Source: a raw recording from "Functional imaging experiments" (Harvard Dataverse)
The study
Two-photon imaging of one mushroom body output neuron type per fly (MBON03, MBON04 or MBON22) in 27 head-fixed Drosophila on an air-supported ball. Each fly has five 5-minute trials, labelled alone, before, during, after-1h and after-2h; some flies met a second, freely moving fly.

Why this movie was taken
It is trial 1 of 5, the control trial, begun 10 min after mounting an adult female inferred from its file label to be single-housed and never given a second fly. MBON03 (MBON-beta'2mp) neurites express both fluorophores. Three panels show one field: top, GCaMP6s (green, calcium); middle, GCaMP6s dF/F, black (0 or less) through purple and orange to pale yellow (1.5 or more), relative to each pixel's 20th percentile; bottom, tdTomato (magenta, calcium-insensitive structural marker). Single plane, 0.311 µm/pixel, orientation unknown; 300 frames 1.00 s apart, each the mean of 8 raw frames, so faster events are blurred. No timed stimulus; walking is not shown. Images are rigidly aligned on tdTomato and smoothed, with exposed edges filled by reflection. Focal drift, deformation and bleaching are uncorrected, so changes shared with tdTomato may not be calcium. The authors excluded the first minute from analysis.

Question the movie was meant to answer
How does calcium signal in MBON03 neurites behave over five minutes in a fly that is alone, with no timed stimulus?

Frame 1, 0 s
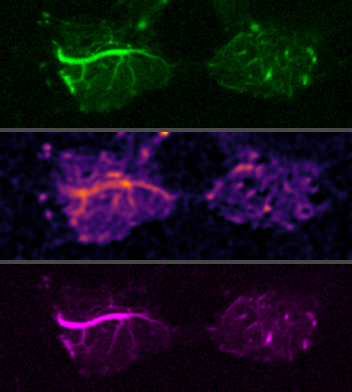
MBON03 reads out the β'2 zone of the mushroom body's medial lobe. In other work, there is one such neuron per hemisphere, and its dendrites fill the lobe opposite its main axon side (PMC4273437). They collect cholinergic input from α'/β' Kenyon cells, PAM dopamine neurons adjust those synapses, and its output is glutamatergic. Activating it together with its M4/M6 neighbours, though not drivers covering fewer of them, makes flies avoid (PMC4273436). GCaMP6s reports its calcium slowly, while tdTomato shows where the neurites lie. This control trial asks how much that activity varies in a fly alone and without timed stimuli.

Two arbors flank a dark gap, probably the dendrites of the two MBON03 cells, one on each side of the midline. In one, a thick neurite runs in the plane and sends side branches into a fine mesh. The other shows mostly short segments and spots, as expected where the plane cuts branches crosswise.

GCaMP6s dF/F is moderately raised across the first arbor, most strongly along the trunk and its branch points, and patchier in the second. This fits neurons above their own low-activity level as scanning starts. One frame cannot separate this from early bleaching, a focus shift or a response to the laser switching on.

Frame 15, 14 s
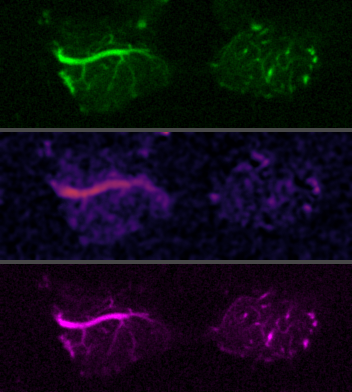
The MBON03 cells go through a large calcium transient as scanning begins. GCaMP6s dF/F along the trunk climbs from about 0.8 to 1.5, the top of the scale, within about 3 s, while trunk tdTomato falls slightly if anything. Bleaching cannot produce that rise, so the raised signal at 0 s was the start of a real event. The second arbor rises and falls at about the same time but more weakly, suggesting drive shared across hemispheres.

No stimulus was timed, but the laser had just switched on. The same cells start three of this fly's four other trials with a similar transient, so a response to scan onset is the likeliest trigger; internal state or walking remain possible.

The trunk takes roughly ten seconds to decline, longer than GCaMP6s usually needs after a brief burst, so firing probably tapers off. The fine mesh loses half its signal by about 9 s, whereas the trunk does so only near 13 s. Thick neurites, with less membrane per volume, probably clear calcium more slowly.

Segments change in both channels in the second arbor, and trunk tdTomato drops by almost a fifth after the peak, so focus drift contributes locally.

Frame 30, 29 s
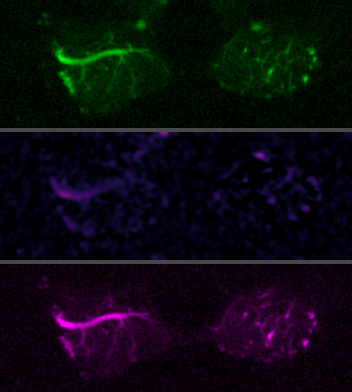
The MBON03 cells enter a second bout, starting before calcium from the first has fully cleared, so their activity recurs within seconds. After a dip at 16-17 s, GCaMP6s dF/F is higher at 19 s across both arbors, and the trunk is strongest near 22 s. By 29 s most of both arbors is near its low level. Trunk tdTomato stays roughly steady through the rise, supporting real calcium entry.

The second arbor is strongest at 19-20 s and already fading at 22 s, while the first is still rising. The onset may be common, but each cell probably also receives its own input, since each draws on the Kenyon cells of a single hemisphere.

The fine mesh reaches half its rise about a second before the trunk, consistent with synaptic entry in fine branches, and again clears sooner. The thick trunk end away from the midline seems to stay raised longest, but tdTomato dims in the rest of the trunk around 25-27 s while the thick end holds. Relative to tdTomato, both parts fall together, so a focus shift rather than slow clearance there makes the late fall uneven.

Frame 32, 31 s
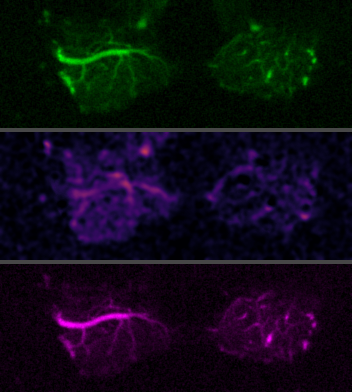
The MBON03 cells begin a third calcium rise, little more than ten seconds after the second began, so in this fly they are active in closely spaced bouts. At 30 s most of the first arbor is still quiet, with only residual calcium along the trunk. By 31 s GCaMP6s dF/F is raised throughout its fine mesh, while the mesh's tdTomato does not brighten to match. A rise this fast and widespread probably reflects many Kenyon cell synapses becoming active together, with depolarisation spreading through the branches.

The mesh joins at the start, ahead of the trunk. The thick trunk end away from the midline seems to gain nothing, but its tdTomato dims by about a tenth in the same second. Relative to tdTomato it rises at least as much as the rest of the trunk, so the plane is moving rather than this end lagging.

The thin midline end and a nearby branch also become clearer in tdTomato, so refocusing adds to their signal. The second arbor rises weakly along its rim and in segments that are rearranging. Its GCaMP6s still gains more than its tdTomato overall, so it is probably joining.

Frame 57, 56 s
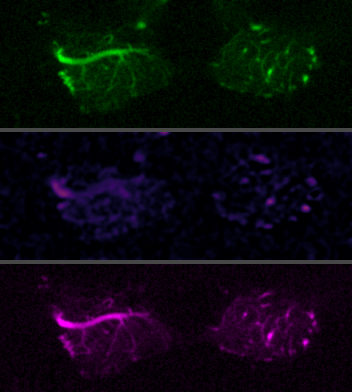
MBON03 turns the third rise into a sustained active bout, with calcium raised from about 31 to 53 s, much longer than before. GCaMP6s dF/F builds along the trunk to a high level at 38-44 s. Trunk tdTomato also gains about a tenth, so refocusing adds a little, but the signal relative to tdTomato still peaks near 39 s. Because GCaMP6s would decay sooner after one brief burst, input and firing probably continued or repeated.

From about 47 s the fine mesh strengthens again, probably a fresh wave of synaptic input. The trunk appears to weaken at 48 s, but its tdTomato dims then; relative to tdTomato its calcium rises with the mesh, so the whole arbor takes part.

The second arbor carries a weaker, diffuse rise at 32-52 s, so drive is probably shared. Its separate spots at 44 and 56 s partly follow tdTomato segments, suggesting focus shifts.

Both arbors fall from about 51 s and are low by 56 s, as if drive stopped and calcium was then cleared. The thick trunk end looks raised at the end mainly because tdTomato has dimmed along the rest of the trunk. A response to the start of laser scanning could contribute to this early activity.

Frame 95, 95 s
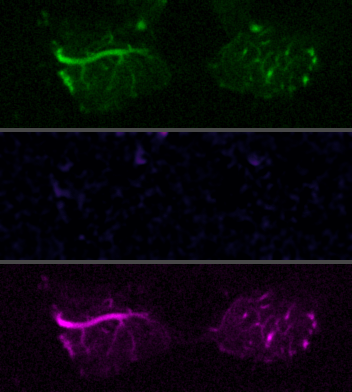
MBON03 falls quiet after its sustained bout, interrupted by one brief, small bout near 91 s. Calcium is at its low level by about 60 s in mesh and trunk alike, while tdTomato still shows the neurites. That fits calcium being pumped out once drive stops. Low dF/F means near the neuron's own minimum, so slow tonic firing may continue.

Isolated spots near the trunk end at 68-76 s do not spread, and trunk tdTomato is dimmed by about a quarter then, so they are probably focus shifts. At 76-78 s the fine mesh of both arbors brightens slightly without its tdTomato changing, probably a very weak event.

At 89-92 s GCaMP6s dF/F rises through the first arbor's mesh, side branches and trunk, reaching about 0.4 along the trunk. tdTomato sharpens at the same time, but the signal relative to tdTomato also rises by about a third, in mesh and trunk together. The second arbor gains little. A short burst of Kenyon cell drive would produce this, and it is over by 95 s.

Activity clustered in the first minute followed by near-quiet fits a response to laser onset. The fly pausing its walking would look the same.

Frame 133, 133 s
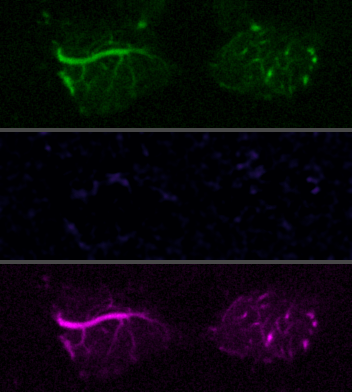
MBON03 stays quiet through this interval, about 40 s since its last small bout. GCaMP6s dF/F remains near the floor in the fine mesh of both arbors. A faint signal runs along the trunk near 114 and 120 s and again near 130 s. Each time trunk tdTomato brightens by about a tenth, the mesh stays flat, and GCaMP6s relative to tdTomato does not rise. Slight refocusing therefore explains these better than a small rise in firing.

At 133 s, weak patches follow the trunk's upper edge and its thin midline end, which is also clearer in tdTomato, pointing to focus rather than calcium. Scattered spots in the second arbor do not spread through its branches. The compact spots above the arbors carry weak tdTomato, and those bright at 108 s appear as the plane shifts and the thick trunk end dims, so they need not report calcium.

The silence fits a drop in Kenyon cell drive or stronger inhibition; without walking data, neither can be confirmed. It also shows that focus shifts of this size do not by themselves imitate a bout.

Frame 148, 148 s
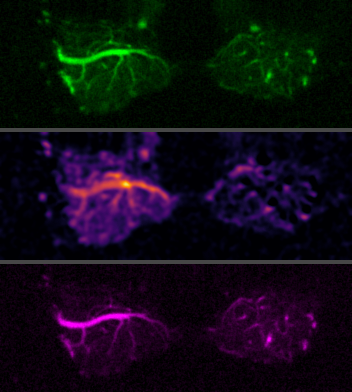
MBON03 breaks its silence with a new spontaneous bout. Both arbors are close to their low level through 146 s. At 147 s the first arbor's mesh is already raised while its trunk barely is, and by 148 s GCaMP6s dF/F is high along the trunk, peaking near a major branch point. Such a quick, widespread onset fits many Kenyon cell inputs arriving together, starting in the fine branches that receive them. A drop in inhibition could do the same; in other work the GABAergic MBON-γ1pedc>α/β suppresses odour responses of M4/M6 neurons such as this one (PMC4893166).

Trunk tdTomato brightens by over a third between 146 and 148 s as the plane shifts, which exaggerates the trunk. Relative to tdTomato the trunk still rises by about half, so calcium entry is real. The thick end away from the midline seems to lag only because its tdTomato dims.

The second arbor rises weakly, and its segments rearrange, but its total GCaMP6s gains well beyond tdTomato, so it joins. The simultaneous shift is perhaps the fly moving; that would link this bout to behaviour, but walking is not shown.

A response to laser onset cannot explain this activity, which returns long after the first minute.

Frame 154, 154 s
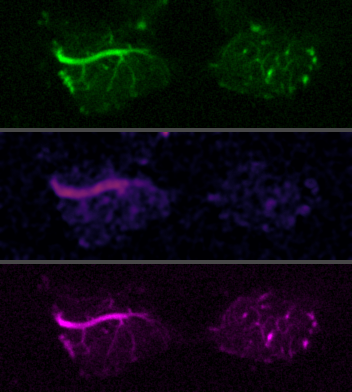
MBON03 ends this bout within about six to eight seconds, far sooner than the sustained bout, so its drive was probably a short burst. The trunk holds high GCaMP6s dF/F until about 152 s, then drops clearly at 153-154 s. That brief hold suggests a little continued firing before calcium clearance takes over.

The mesh peaks at 148 s and declines from 150 s, losing half its signal by 153 s, while the trunk is still near its maximum at 150-151 s and halves only around 154-155 s. This again fits rapid changes in fine branches and slower clearance in the trunk.

Calcium appears to even out along the trunk as the hot branch point fades and the thick end away from the midline brightens. tdTomato shifts the same way, dimming at the branch point and recovering at the thick end, so the focal plane is moving back rather than calcium spreading. The midline end dims in both channels for the same reason.

In the second arbor, the rim signal gives way to a weak, diffuse rise at 150-152 s that fades with the first arbor, which supports its participation.

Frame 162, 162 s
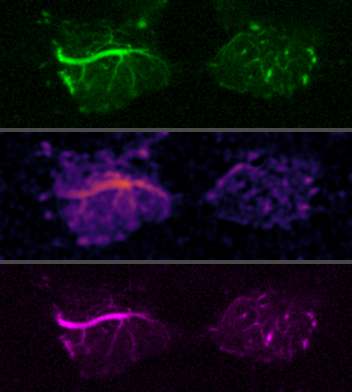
MBON03 clears the last bout almost completely, then starts another, so it is active in closely spaced bouts again. The mesh is nearly at its floor by 156-157 s, while trunk calcium fades until 160 s, as expected if thick neurites clear slowly. The trunk and side branches sharpen in tdTomato at 155 s as the mesh falls, so slight refocusing exaggerates them there.

At 161 s GCaMP6s dF/F rises across the first arbor's mesh while the trunk is only weakly raised; by 162 s the trunk is strongest near the same major branch point. This order supports synaptic entry in fine branches followed by build-up where they converge, probably from renewed Kenyon cell drive or reduced inhibition. Trunk tdTomato gains about a sixth between 160 and 162 s, part of its brightening, but the mesh rise is mostly calcium. The thick end rises in step with the rest of the trunk once its slightly dimmer tdTomato is allowed for.

The second arbor brightens weakly, in a rim pattern that focus helps to shape. Its GCaMP6s nevertheless climbs clearly relative to tdTomato, so the other cell joins this bout.

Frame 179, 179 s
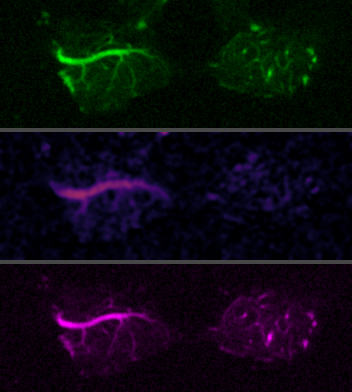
MBON03 builds the new bout into a strong one and holds it for several seconds. GCaMP6s dF/F reaches the upper part of the scale along the trunk by 165 s and stays high through 171 s, with the mesh also raised. Trunk tdTomato brightens too around 166-167 s, which sharpens that peak, but relative to tdTomato the calcium signal reaches a plateau from 164 to 172 s. GCaMP6s would decay sooner after one brief burst, so firing probably continued. Drive therefore lasted longer than at 148-154 s, but less than in the sustained bout.

The peak seems to move from the major branch point toward the thick end away from the midline by 171 s. tdTomato changes in the same way along the trunk, so this is better read as a slow focus shift than as calcium filling the thick end late. The mesh weakens from 173 s and is low by 179 s, while about half of the trunk's signal remains, consistent with slower clearance in thick neurites, though some tapering firing is possible.

The second arbor carries a weaker, diffuse rise at 163-171 s that fades by 176 s. Its tdTomato changes little, so both sides probably share drive.

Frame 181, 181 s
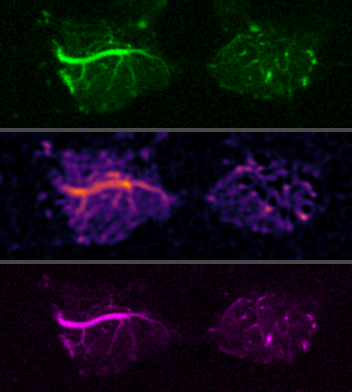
MBON03 fires again before its trunk has cleared calcium from the last bout, so the new rise adds to what is left. At 180 s the first arbor's mesh is only slightly stronger and the trunk is unchanged. By 181 s GCaMP6s dF/F has jumped along the trunk, side branches and whole mesh. Trunk tdTomato brightens by nearly a fifth in that second, so refocusing makes up much of the trunk's jump. The mesh rises with little change in its tdTomato, which is the better evidence of calcium entry. Its speed and breadth again fit a renewed burst of Kenyon cell drive or a release from inhibition.

The trunk is brightest at the major branch point and near the side branch toward its thick end, partly because new calcium adds to residual calcium there.

The thin midline end and fine branches sharpen in tdTomato too. The second arbor's rim and spots change with its rearranging segments, but its overall GCaMP6s gains more than its tdTomato, so the other cell probably joins. Focus shifts also accompanied the onsets at 31 and 148 s, which hints that MBON03 activity may accompany body movement, though walking is not shown.

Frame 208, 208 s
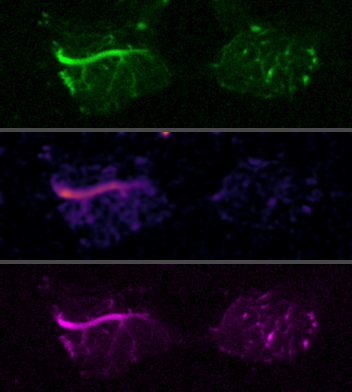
MBON03 turns this rise into a second sustained bout: calcium is raised at every moment from 181 to about 207 s, rather longer than the 31-53 s bout. Within it the first arbor peaks about three times, near 187, 194 and 202 s, with the mesh swinging most and the trunk easing only slightly between. Calcium from one burst would have decayed, so drive probably came in repeated waves, and a response to laser onset cannot explain long bouts in general.

The trunk's brightest point shifts toward the thick end by 203 s. tdTomato dims along the rest of the trunk after 200 s while the thick end recovers, so focus explains this better than calcium accumulating there. By 208 s the mesh has lost about half its signal and the trunk more slowly follows, so drive probably dropped sharply after 203 s.

The second arbor rises with the wave at 187-189 s, sinks to a low near 196 s, then rises diffusely at 198-204 s and falls with the first. Both sides therefore probably share drive, unequally. Thin branches shift in both channels during the bout, consistent with movement throughout it, not only at onset.

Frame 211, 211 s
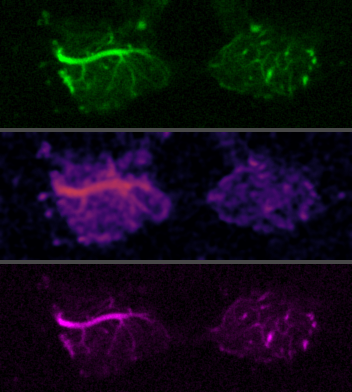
MBON03 fires again before its trunk has cleared the second sustained bout, so the drop in drive was only a pause. At 209 s the trunk is still losing calcium and the mesh is at its lowest since that bout began. From 210 s GCaMP6s dF/F climbs through the mesh, and by 211 s it is raised in side branches, the thin midline end and the whole trunk, while trunk tdTomato does not brighten to match. Renewed Kenyon cell drive or release from inhibition would both produce this. The mesh gains most for its starting level, whereas the trunk, thick end included, adds to what calcium remained.

The second arbor joins within the same second or so, and is if anything slightly ahead, reaching much of its rise at 210 s. Its uneven spots then may include movement, but the diffuse rise at 211 s comes without general tdTomato brightening, so shared drive at onset is well supported. The midline branches also sharpen in tdTomato, another onset coinciding with a small focus shift, possibly from body movement.

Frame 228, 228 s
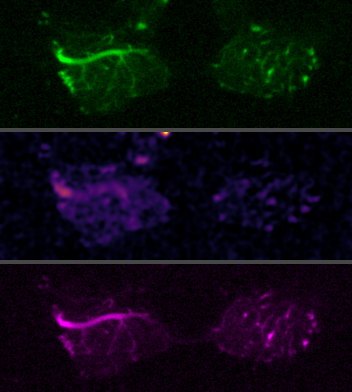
MBON03 sustains this third closely spaced bout for about ten seconds, then lets it go, having been active for nearly all the time since 181 s. GCaMP6s dF/F along the trunk seems to peak at 214 s and ease at 217 s, but trunk tdTomato dims by over a tenth in between. Relative to tdTomato, trunk calcium goes on rising to about 217-219 s, and the mesh is strongest at 218-219 s. Drive therefore probably built up or was renewed late in the bout. From 220 s calcium falls in both mesh and trunk.

At 228 s only the thick end looks clearly raised, but tdTomato along the rest of the trunk is down by about a fifth. Allowing for that, the whole trunk still holds about half of its bout calcium and the mesh somewhat less, again consistent with slower clearance in thick neurites once Kenyon cell drive drops.

The second arbor stays weakly and diffusely raised until about 221 s, then fades slightly ahead of the first, supporting shared but unequal drive. Its remaining spots at 228 s largely match tdTomato segments. A faint tdTomato neurite now appears across the midline, another sign of changed focus.

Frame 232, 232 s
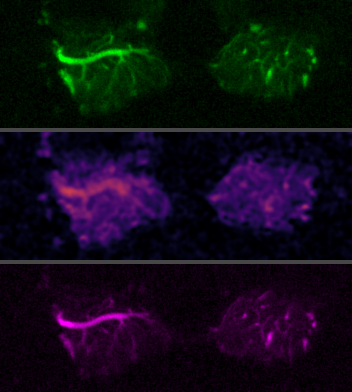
MBON03 starts another bout only seconds after the last one subsided, and both hemispheres clearly join. Through 230 s the trunk looks low apart from its thick end, but its tdTomato has dimmed by almost a third; relative to tdTomato about half of the bout calcium is still there, so this rise too adds to a remainder. At 231 s GCaMP6s dF/F rises through the first arbor's mesh and trunk and diffusely through the second arbor, and both are stronger at 232 s.

The trunk refocuses at the same moment, which inflates its rise. The mesh and the second arbor brighten without matching tdTomato, so they carry the evidence for shared onset. Common Kenyon cell drive or shared release from inhibition could produce it, though one-second frames cannot show which side leads.

The second arbor's isolated spots at 230 s precede its general rise and sit among rearranging tdTomato segments, so they are probably movement. The midline neurite also fades from view by 231-232 s, linking another onset to a focus shift, possibly from the fly moving.

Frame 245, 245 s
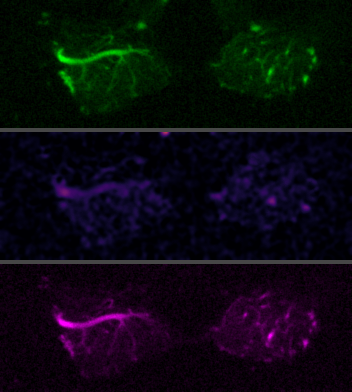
MBON03 carries the shared bout to a strong level and then lets it subside, so calcium is raised for about 12-14 s from onset at 231 s. GCaMP6s dF/F along the trunk climbs until 236 s, but part of that climb is refocusing; relative to tdTomato the trunk reaches a plateau by 233 s and holds it to 239 s, so Kenyon cell drive probably continued for several seconds. The fall from 240 s is gradual, suggesting tapering firing. At 245 s the mesh is low and the trunk looks only faintly raised. Its tdTomato has dimmed by about a seventh since 239-241 s, so the trunk still holds more calcium than it appears to.

The thick end is already among the brightest parts at 234 s. It keeps pace with the rest of the trunk when tdTomato is taken into account, so the trunk appears to fill and empty as one.

The second arbor is strongest at 232-234 s and stays diffusely raised, then fades with the first, supporting shared, unequal drive. Its lingering spots at 245 s sit on tdTomato segments, so they probably reflect focus.

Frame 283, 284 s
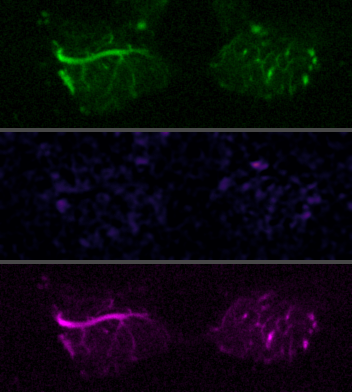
MBON03 sinks back to quiet after its run of closely spaced bouts, but slowly, with calcium lingering at a low level for about 20 s. At 251 s the trunk looks completely dark while patches of mesh are raised. Its tdTomato has lost about a third as the plane moved off it; relative to tdTomato trunk, thick end and mesh all remain modestly raised, so the usual order of clearance is not reversed. Weak firing probably continued.

At about 254 and 257-258 s GCaMP6s is modestly and diffusely raised through the first arbor's mesh. That is probably brief or weak Kenyon cell drive, and the second arbor shows no clear counterpart, so drive is not always shared visibly. Calcium then drains away and both arbors are near their low level by 265 s.

Another faint rise at 272-274 s comes as the trunk sharpens in tdTomato; the mesh gains slightly beyond its tdTomato, so a very small event is possible. Persistent patches beside the thick end do not spread and probably reflect focus. The neuron thus alternates between clusters of bouts and quiet without a timed stimulus, though uncorrected bleaching could deepen this late floor.

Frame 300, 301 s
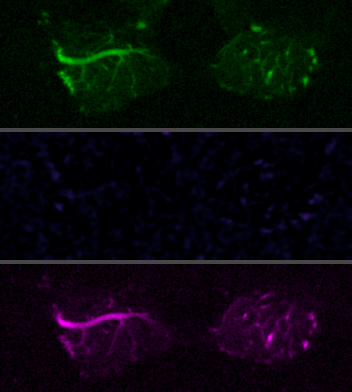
MBON03 ends the trial quiet, with no clear bout since the small rises near 254-258 s. At 287 s, GCaMP6s dF/F appears in patches around the trunk and mesh while the trunk itself stays dark. Trunk tdTomato falls to little more than half its usual level at the same moment, so the tissue probably moved through the focal plane. This large shift brings no bout, so brain movement can occur without MBON03 activity even though several onsets coincided with smaller shifts.

Faint trunk signal at 290-292 s, and a stronger rise at 297-298 s along the trunk, midline end and side branches, come with sharp tdTomato neurites and little mesh signal. The rise has gone by 300-301 s, so refocusing probably explains much of it, though a brief, weak calcium event remains possible.

Over five minutes alone, MBON03 therefore alternates between bouts lasting seconds to over 20 s, often chained so closely that calcium does not clear between them, and quiet spells. Changing Kenyon cell drive, inhibition or internal state could set this pattern; this movie cannot separate them.

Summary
MBON03 gathers mushroom body input, which in other work comes largely from Kenyon cells of one hemisphere per cell (PMC4273437). Here calcium in the two cells' arbors switches between clustered bouts and quiet. A large transient peaks about 3 s after scanning starts; three of this fly's four other trials open similarly, so laser onset probably contributes. A second bout peaks near 19-22 s, and a sustained one lasts from about 31 to 53 s. Both arbors are then near their floor from 60 to 146 s, except for a very weak event at 76-78 s and a brief, small bout at 89-92 s. Bouts return at 147-155, 161-177, 181-208, 210-228 and 231-245 s; from 181 s calcium does not clear between them. It drains slowly until about 265 s, with small rises near 254-258 s, and the trial ends quiet.

The fine mesh rises before the trunk and clears sooner. Trunk tdTomato swings by tens of percent with focus, often at onsets, so the trunk's size and shape changes are only partly calcium; the mesh, and the signal relative to tdTomato, confirm the bouts. Sustained Kenyon cell drive or reduced inhibition could produce them. The second arbor follows most bouts more weakly, suggesting shared but unequal drive.

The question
Partly answered. In this fly, MBON03 calcium fluctuates strongly without timed stimuli: bouts lasting seconds to over 20 s cluster between quiet spells, the longest about 55 s (92-146 s). High signal at 39, 165-171, 203 and 236 s, against the floor at 112, 145 and 265 s, shows this best. The pattern survives exclusion of the first minute and recurs in this fly's other trials, so laser onset cannot explain it all. Patches such as those at 287 s reflect focus. The cause is not answered, since walking and inputs are not shown, and dF/F cannot reveal absolute firing. One fly cannot establish what is typical.

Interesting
1. The mesh reaches half its rise about 0.3-1.2 s before the mid-trunk in all seven bouts that could be timed, and often clears seconds sooner (18-29, 147-160 s). Distributed synaptic entry in fine branches with slower filling and clearance in thick neurites could explain this. Fairly sure of the order, less of its size at one frame per second. The thick trunk end's apparent lag and lingering disappear relative to tdTomato, so they are focus. Fast volumetric imaging with voltage and calcium indicators would test it.

2. The arbors, probably two different cells, activate together but unequally (correlation about 0.93 relative to tdTomato), most clearly at 231-232 s; the second fades first at 19-22 s. Common drive with side-specific strength is possible. Fairly sure of shared timing, unsure of inequality, because the plane cuts each arbor differently. Volumetric imaging of both sides, with Kenyon cells silenced on one side, would test it.

3. The second arbor's tdTomato pattern shifts more than expected by chance when the first arbor's calcium starts to rise (147, 181, 210, 231 s), here and in three of the fly's four other trials. Brain movement from a behaviour that accompanies bouts could do this. Moderately confident of the coincidence, not the cause: most large shifts, such as those at 72 and 79 s, bring no bout. Correlating tdTomato displacement with synchronised walking and proboscis video would test it.

